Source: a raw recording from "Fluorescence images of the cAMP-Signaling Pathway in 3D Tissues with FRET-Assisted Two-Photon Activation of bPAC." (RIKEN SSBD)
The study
The authors fuse the light-activated adenylyl cyclase bPAC to mTFP1, a two-photon antenna that passes energy to bPAC by FRET (2pabPAC), to aim cAMP production at chosen cells in 3D tissue. PKA activity is read with the sensor Booster-PKA.

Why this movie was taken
It is one of a set of cyst and mouse liver recordings, including controls. It shows a live 3D cyst of MDCK dog kidney cells with Booster-PKA and 2pabPAC. The archive labels it a negative control without saying why; stimulus labels are unverified. Two-photon imaging, 1040 nm; mean of 5 central z planes 2 µm apart; 0.221 µm/pixel. Left: sensor brightness. Right: smoothed acceptor/donor ratio (channels inferred) over the baseline median, shaded by brightness, blue 0.80 to red 1.35 or more; higher means more PKA activity. Three runs of 5 frames, every 300 s: baseline (0-1200 s), after local two-photon stimulation of one cell (1403-2603 s), after whole-field one-photon light, inferred blue (2882-4083 s). Black frames 6 and 12 mark the pauses, when light was presumably given; exact times, doses and target are unknown. No motion or bleaching correction, so the ratio may drift slowly.

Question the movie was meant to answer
Does the PKA sensor ratio change after local two-photon stimulation or whole-field light, and if so, where and when?

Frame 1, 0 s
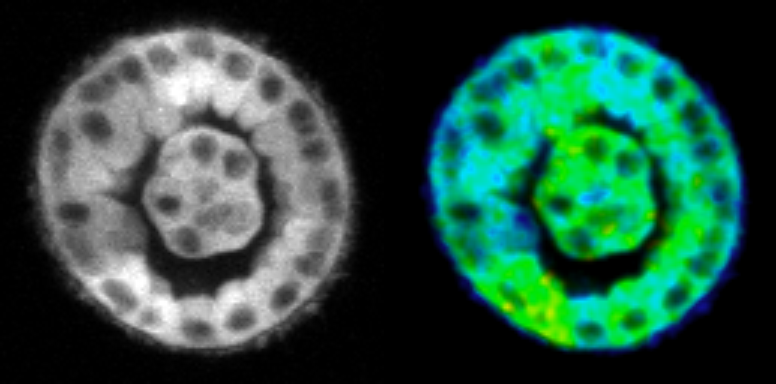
The MDCK cells have built a hollow epithelial cyst about 72 µm across: a wall whose basal side faces the surrounding matrix and whose apical side faces a fluid-filled lumen. Most of the wall is one cell layer. On its thickest side, though, flattened nuclei lie along the basal edge outside a larger, deeper nucleus, so cells there are probably stacked or cut obliquely. Elsewhere the nuclei, dark because the sensor is largely kept out of them, sit toward the basal side, as expected of polarised cells, and many apical surfaces bulge inward. A rounded cluster of several cells occupies much of the lumen, so this cyst is incompletely hollowed; those cells probably failed to join the wall or were left inside it.

In such epithelia, adenylyl cyclases make cAMP, which frees PKA's catalytic subunits, while phosphodiesterases and phosphatases reverse the signal; in MDCK cysts, cAMP is known to promote chloride and fluid secretion into the lumen. PKA phosphorylation of Booster-PKA raises its FRET ratio. The experiment asks whether exciting 2pabPAC in one cell, then lighting the whole cyst, adds enough cAMP to do this, although the negative-control label leaves open whether any response should be expected.

For now the cyst is unstimulated, with ratios mostly near baseline. The luminal cluster averages about 1.03 and one brightly expressing wall group reaches about 1.1, above many neighbours. These could reflect basal PKA activity, including any dark activity of bPAC, which raised resting PKA in neurons [PMC8522238], or sensor level and optical differences. Each region's later change therefore matters more than its starting value.

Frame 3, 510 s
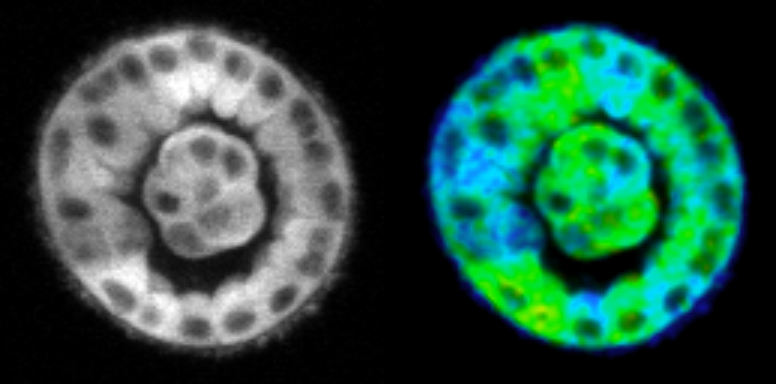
Before any stimulus, the cyst's cells are holding individual PKA set points rather than responding together. Some wall cells on the side where the wall is thickest drift to a slightly lower ratio, while a few neighbours nearer the top of the wall edge up. Several of these differences stop near cell borders, suggesting that each cell sets its own balance of cAMP production, breakdown and phosphatase activity. Sensor amount alone does not explain them: one brightly expressing wall group stays high, yet another equally bright group reads low. Because the shifts are small, measurement noise and slow drift remain possible, and they mark the background any later response must exceed.

The luminal cluster becomes more lobed, with clearer grooves between its cells, and one cell's ratio falls slightly. The cells have probably rounded or shifted against each other, although a small focus change could contribute. The wall and lumen otherwise keep their shape, with no obvious swelling.

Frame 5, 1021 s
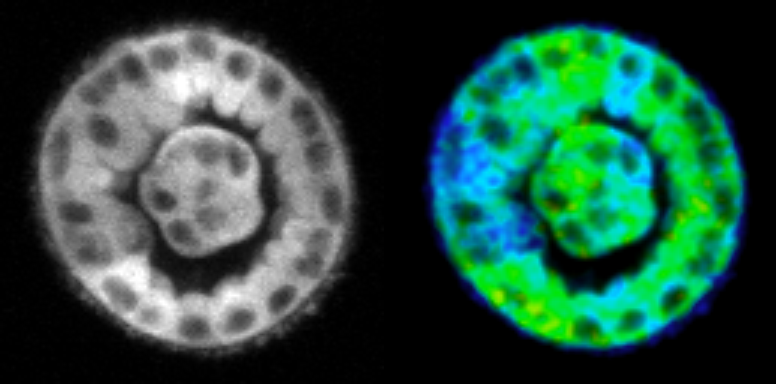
PKA readout keeps shifting cell by cell although no stimulus has been given. One brightly expressing cell at the top of the wall climbs from about 0.97 to 1.05, joining the neighbour that rose earlier, while the next cell stays near 0.92 behind a sharp border. Such borders suggest that each cell sets its own PKA and phosphatase balance, and the rise shows how far one cell can drift unprovoked. The low-ratio cells of the thick wall and the high-ratio bright group keep their ranks.

On the side of the luminal cluster away from the thick wall, the ratio falls a little further, from about 1.00 to 0.97, while the thinner wall facing it edges up from about 0.99 to 1.04. These opposite drifts may reflect slow changes in cAMP turnover, or different cells entering the plane.

The cluster becomes slightly rounder and some grooves between its cells fade. Since the start its trackable nuclei have moved up to about 2 µm, compared with mostly under 1 µm in the wall, but they keep their order and the cluster keeps its cross-section. The cells have therefore not exchanged neighbours in these planes. Slight rounding, rolling or a small depth change would all look like this. The lumen shows no clear expansion.

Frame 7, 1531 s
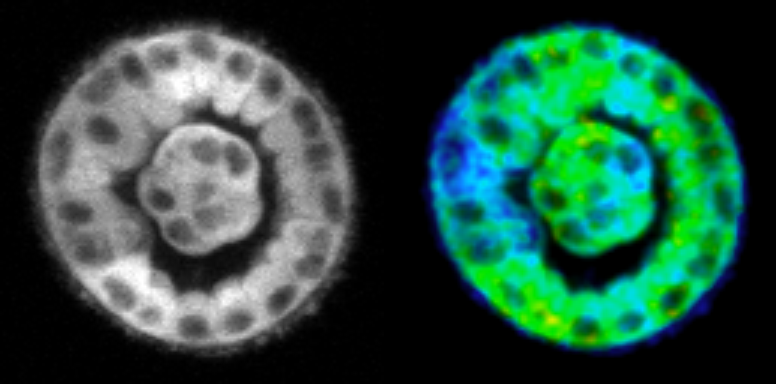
The local two-photon stimulus has not produced a clear PKA response. In this first frame after the pause, no single cell stands out with a strong rise and no high-ratio zone spreads to its neighbours; the cyst changes less than over any other step between frames. The frame was taken 203 s after the last baseline frame. In neurons, a brief flash on a bPAC variant raised Booster-PKA to a peak at about 2 minutes, with return after about 10 [PMC8522238], so a response with that time course should still be visible. If bPAC in the target made cAMP, too little probably accumulated to shift the balance between PKA and phosphatases, or the target lies outside these planes. A one-cell rise below about 10% would be hard to tell from noise.

Small rises are limited to the upper part of the thinner wall and the thick-wall cell bulging beside the bright group, about 4-5% each. The outer thick wall meanwhile falls slightly to its lowest level so far, near 0.85. These scattered, opposed shifts fit slow drift better than cAMP from one source.

A cleft between cluster and thick wall opens slightly, probably through small cell movements or a focus shift, without swelling of the cyst.

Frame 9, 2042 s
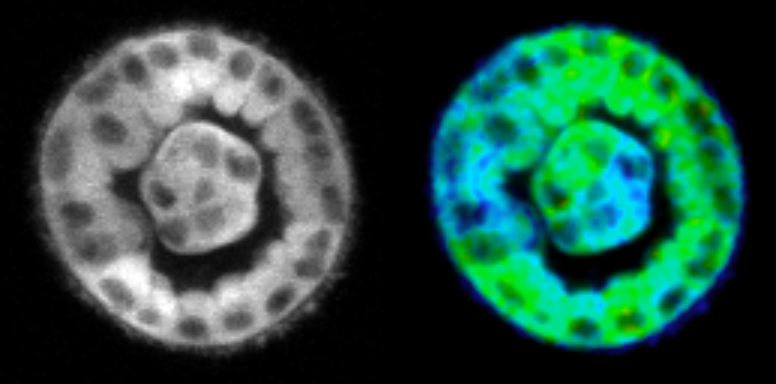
About 10 to 13 minutes after the presumed local stimulus, PKA readout has changed by about 10% in several places, but in both directions. One brightly expressing cell at the top of the wall, low throughout baseline, rises in two steps from about 0.94 to 1.05. It is the nearest candidate for a local bPAC response, but its neighbour rose as much before any light, and the step in the first post-stimulus frame was only about 0.02. The outer thick wall also recovers, from about 0.85 to 0.91, while the thinner wall shows no net trend.

Against these rises, the basal part of the bright group beside the thick wall falls from about 1.12 to 0.99. The whole luminal cluster falls about 4%, on both sides: the half facing the thinner wall reaches about 0.92, while the other half slips to near baseline. They meet at a fairly sharp line, probably a cell border, so these cells may hold separate PKA states. Phosphodiesterase or phosphatase activity may be outpacing cAMP supply in the falling cells. However, the cluster's decline began before the stimulus and its outline is becoming more angular, so slow drift or a change in imaged depth could explain it.

Rises and falls at separated sites do not map cAMP spreading from a single source, and the cyst does not swell.

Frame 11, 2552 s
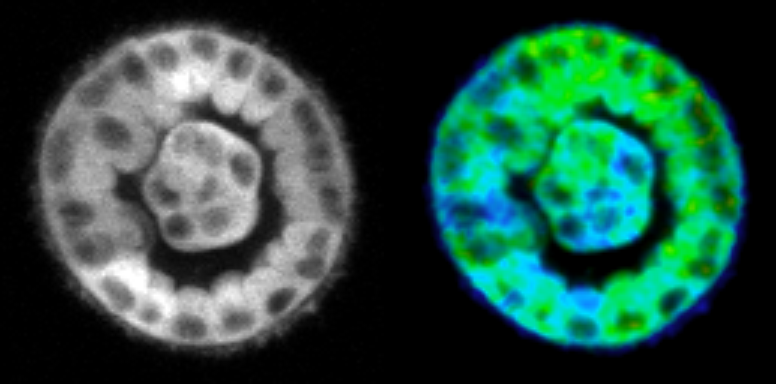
By the end of the post-stimulus run, PKA readout is still drifting separately in different cells, with no source-centred rise from bPAC. The outer cells of the thick wall's upper part climb further, from about 0.91 to 0.98. They have regained what they lost during baseline, so recovery from a low point fits as well as any response to light. The dark-nucleus cell beneath them stays low.

The fall in the brightly expressing group beside the thick wall spreads: its basal part stays low near 0.99, and now the cell next to it drops from about 1.04 to 0.95, with a smaller fall in the wall cell at the cyst's base. The equally bright group at the top holds its ratio or rises slightly, so sensor amount alone cannot explain the fall. Phosphatases and phosphodiesterases may be gaining on PKA in those cells, but uneven bleaching or small movements through the planes remain plausible.

In the luminal cluster, the low half falls further, then partly recovers, and its border with the other half blurs, so that sharp split was not stable.

The cyst outline keeps its size. Over minutes this is only a weak test of secretion, since cAMP-driven growth of MDCK cysts is usually followed over days [PMC3594167]. This uneven, drifting state is the reference for the coming whole-field light.

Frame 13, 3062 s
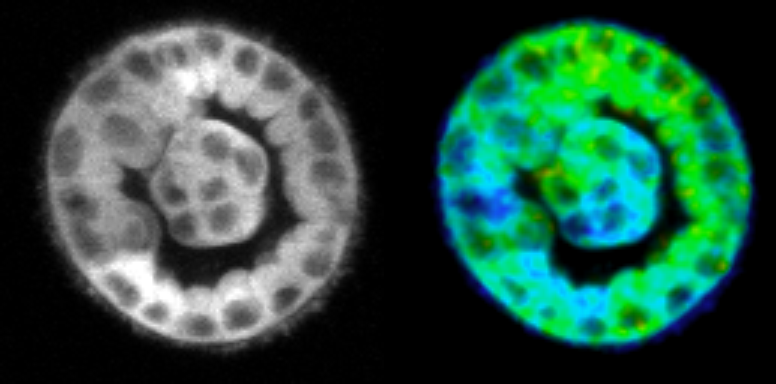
Whole-field light has not switched PKA on across the cyst. In this first frame after the second pause, 279 s after the previous one, the cyst-wide mean is only about 1% higher, although the light should have reached every cell carrying 2pabPAC. Light-activated bPAC makes cAMP within seconds, and PKA sensors follow within minutes in neurons [PMC8522238], so a strong response should already show. Either little cAMP was made, or the sensor could not report it; the unexplained negative-control design could account for either, and a slower response is not excluded.

The thinner wall reads about 5-7% higher and the top of the wall slightly higher, the nearest thing to a shared rise. The outer thick-wall cells fall, however, losing about half or more of their recent gain, and the bright group beside them stays low. In the luminal cluster, the side near the cleft edges up while a cell at its lower edge eases down.

Nuclei in the cluster and wall change size and clarity while the whole cyst shifts sideways by about 1.7 µm, so different cell depths probably entered the planes. That weakens small local comparisons, including the thinner wall's rise. The cyst shows no swelling.

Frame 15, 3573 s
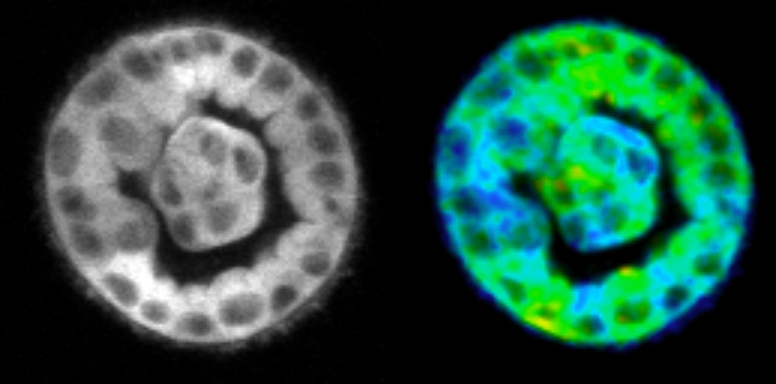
About 10 to 15 minutes after the presumed whole-field light, the cyst still shows no shared PKA rise. If bPAC were making cAMP in every cell, the ratio should climb together, but neighbours move in opposite directions. In the thick wall, the cell bulging into the lumen below the cleft falls from about 1.00 to 0.95, and the large-nucleus cell drops around its nucleus, where sparse sensor makes the ratio less reliable.

The brightly expressing group beside them rises over both steps, most at its basal edge, from about 0.99 to 1.11. This recovery weakens bleaching as the explanation for its earlier fall; reversible PKA and phosphatase balance, or movement through the planes, fits better.

The thinner wall loses the rise it showed just after the light, falling from about 1.05 to 0.97-1.01. A brief rise and decay is what a short cAMP pulse could produce, but it is confined to one stretch of wall and began with the shift in imaged depth, so it is weak evidence for one.

In the luminal cluster, the lower side partly recovers while the upper outer rim falls. Its central nuclei fade or shift, so different cell depths probably contribute. The cyst shows no swelling.

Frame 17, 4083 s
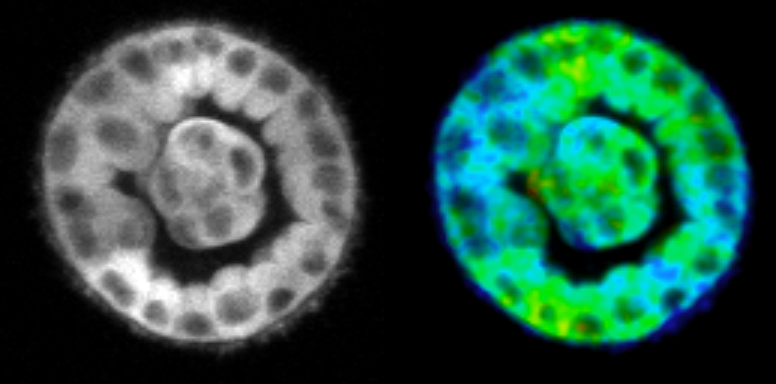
The cyst ends the recording without a shared PKA rise, 20 to 25 minutes after the presumed whole-field light, which argues against a late bPAC response within this window. The cells keep drifting in opposite directions. The thinner wall continues to fall, to about 0.95, while the higher ratio of the brightly expressing group extends into its neighbour at the cyst's base, which rises from about 0.95 to 1.03 in the last step. cAMP made in every cell should not produce this pattern.

In the luminal cluster, the side facing the thinner wall climbs from about 0.95 to 1.01, undoing its long decline, while the opposite half eases to about 0.99. The cluster therefore becomes more even, with no fall at its centre. The thick-wall cell bulging below the cleft slightly recovers; the large-nucleus cell changes little. Local cAMP turnover and phosphatase activity could fluctuate this way, but noise and small depth changes could too.

The cyst keeps its outline, although that is a weak test of secretion over so short a time. The result fits a negative control, but without a known PKA activator, the movie cannot separate absent cAMP production from an unresponsive sensor.

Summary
This MDCK cyst is a polarised epithelial wall, probably stacked on its thick side, around a lumen that still holds a cluster of cells. In such cells, cAMP made by adenylyl cyclases, including light-activated bPAC, frees PKA's catalytic subunits. PKA then phosphorylates Booster-PKA, raising its ratio, while phosphodiesterases and phosphatases reverse the signal.

Times here are acquisition times. During baseline (0-1200 s), cells already differed and drifted: the outer thick wall fell, one top wall cell rose by about 0.1, and the bright group near the cyst's base stayed high. After the presumed local stimulus (1403-2603 s), no clear source of PKA activation appeared. By 2003 s another top cell had risen about 0.1, the whole cluster had fallen about 4%, and the bright group had begun to fall; the outer thick wall regained its baseline loss by 2603 s. After the presumed whole-field light (2882-4083 s), the thinner wall rose 5-7%, then fell to about 0.95, while the bright group recovered from 3482 s and the cluster's low side by 4083 s. The cyst kept its outline within about 1%, a weak test of secretion over an hour. A sideways shift of about 1.7 µm with a probable depth change at the second pause adds uncertainty.

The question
The sensor ratio changes, but not in a way attributable to either stimulus. The first frames came 203 s and 279 s after the last pre-stimulus frames, soon enough to catch a PKA rise lasting about 10 minutes, as a brief flash on a bPAC variant gave in neurons [PMC8522238]. The first pause was followed by the smallest step-to-step change of the recording. After whole-field light, the cyst mean rose only about 1%, then neighbours moved in opposite directions. Local extremes grew from about 0.11 during baseline to 0.14-0.15 within each later run, but included falls as large as rises.

The movie answers partly: it shows no strong local or cyst-wide response in the imaged planes. A one-cell rise below about 10%, or one outside these planes, could be missed. It cannot say why PKA stayed unresponsive, because the light delivery, the target and the sensor's ability to respond are unverified. Dark bPAC activity could also raise resting PKA, as it does in neurons [PMC8522238].

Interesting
1. Top wall cells rose by about 0.1 at different times, two or more before any light and one between 1403 and 2003 s, with sharp borders between them. The rises are fairly certain, their cause uncertain. Because one comes just after the stimulus, it could be mistaken for a response. Unstimulated cysts, a recorded target position and a phosphorylation-dead sensor would separate response, drift and optics.

2. The bright group's ratio falls from about 1.12 to 0.99, then recovers (1403-4083 s), and its neighbour at the base rises last. Simple bleaching would not reverse, so PKA-phosphatase balance may fluctuate there. Confluent MDCK cells can activate PKA in neighbours through released PGE2, in bursts that decay within several minutes [PMC10945702]. This slower change does not match that well, and sampling every 5 minutes could miss a burst. Confidence is low because of movement. Faster volumetric imaging with and without a COX inhibitor would test this.

3. The luminal cluster's ratio fell from about 1.03 to 0.95 by 2303 s and recovered to 1.00, starting before any light, while the wall mean stayed within about 1%. Its outline and nuclei shifted slightly, without visible neighbour exchange. These cells may regulate PKA separately because they lack stable anchorage, or rolling may bring different cells into view. The change is fairly certain, its cause is not. Full z-stacks with membrane, cadherin and caspase reporters would show whether they move, join the wall or die.

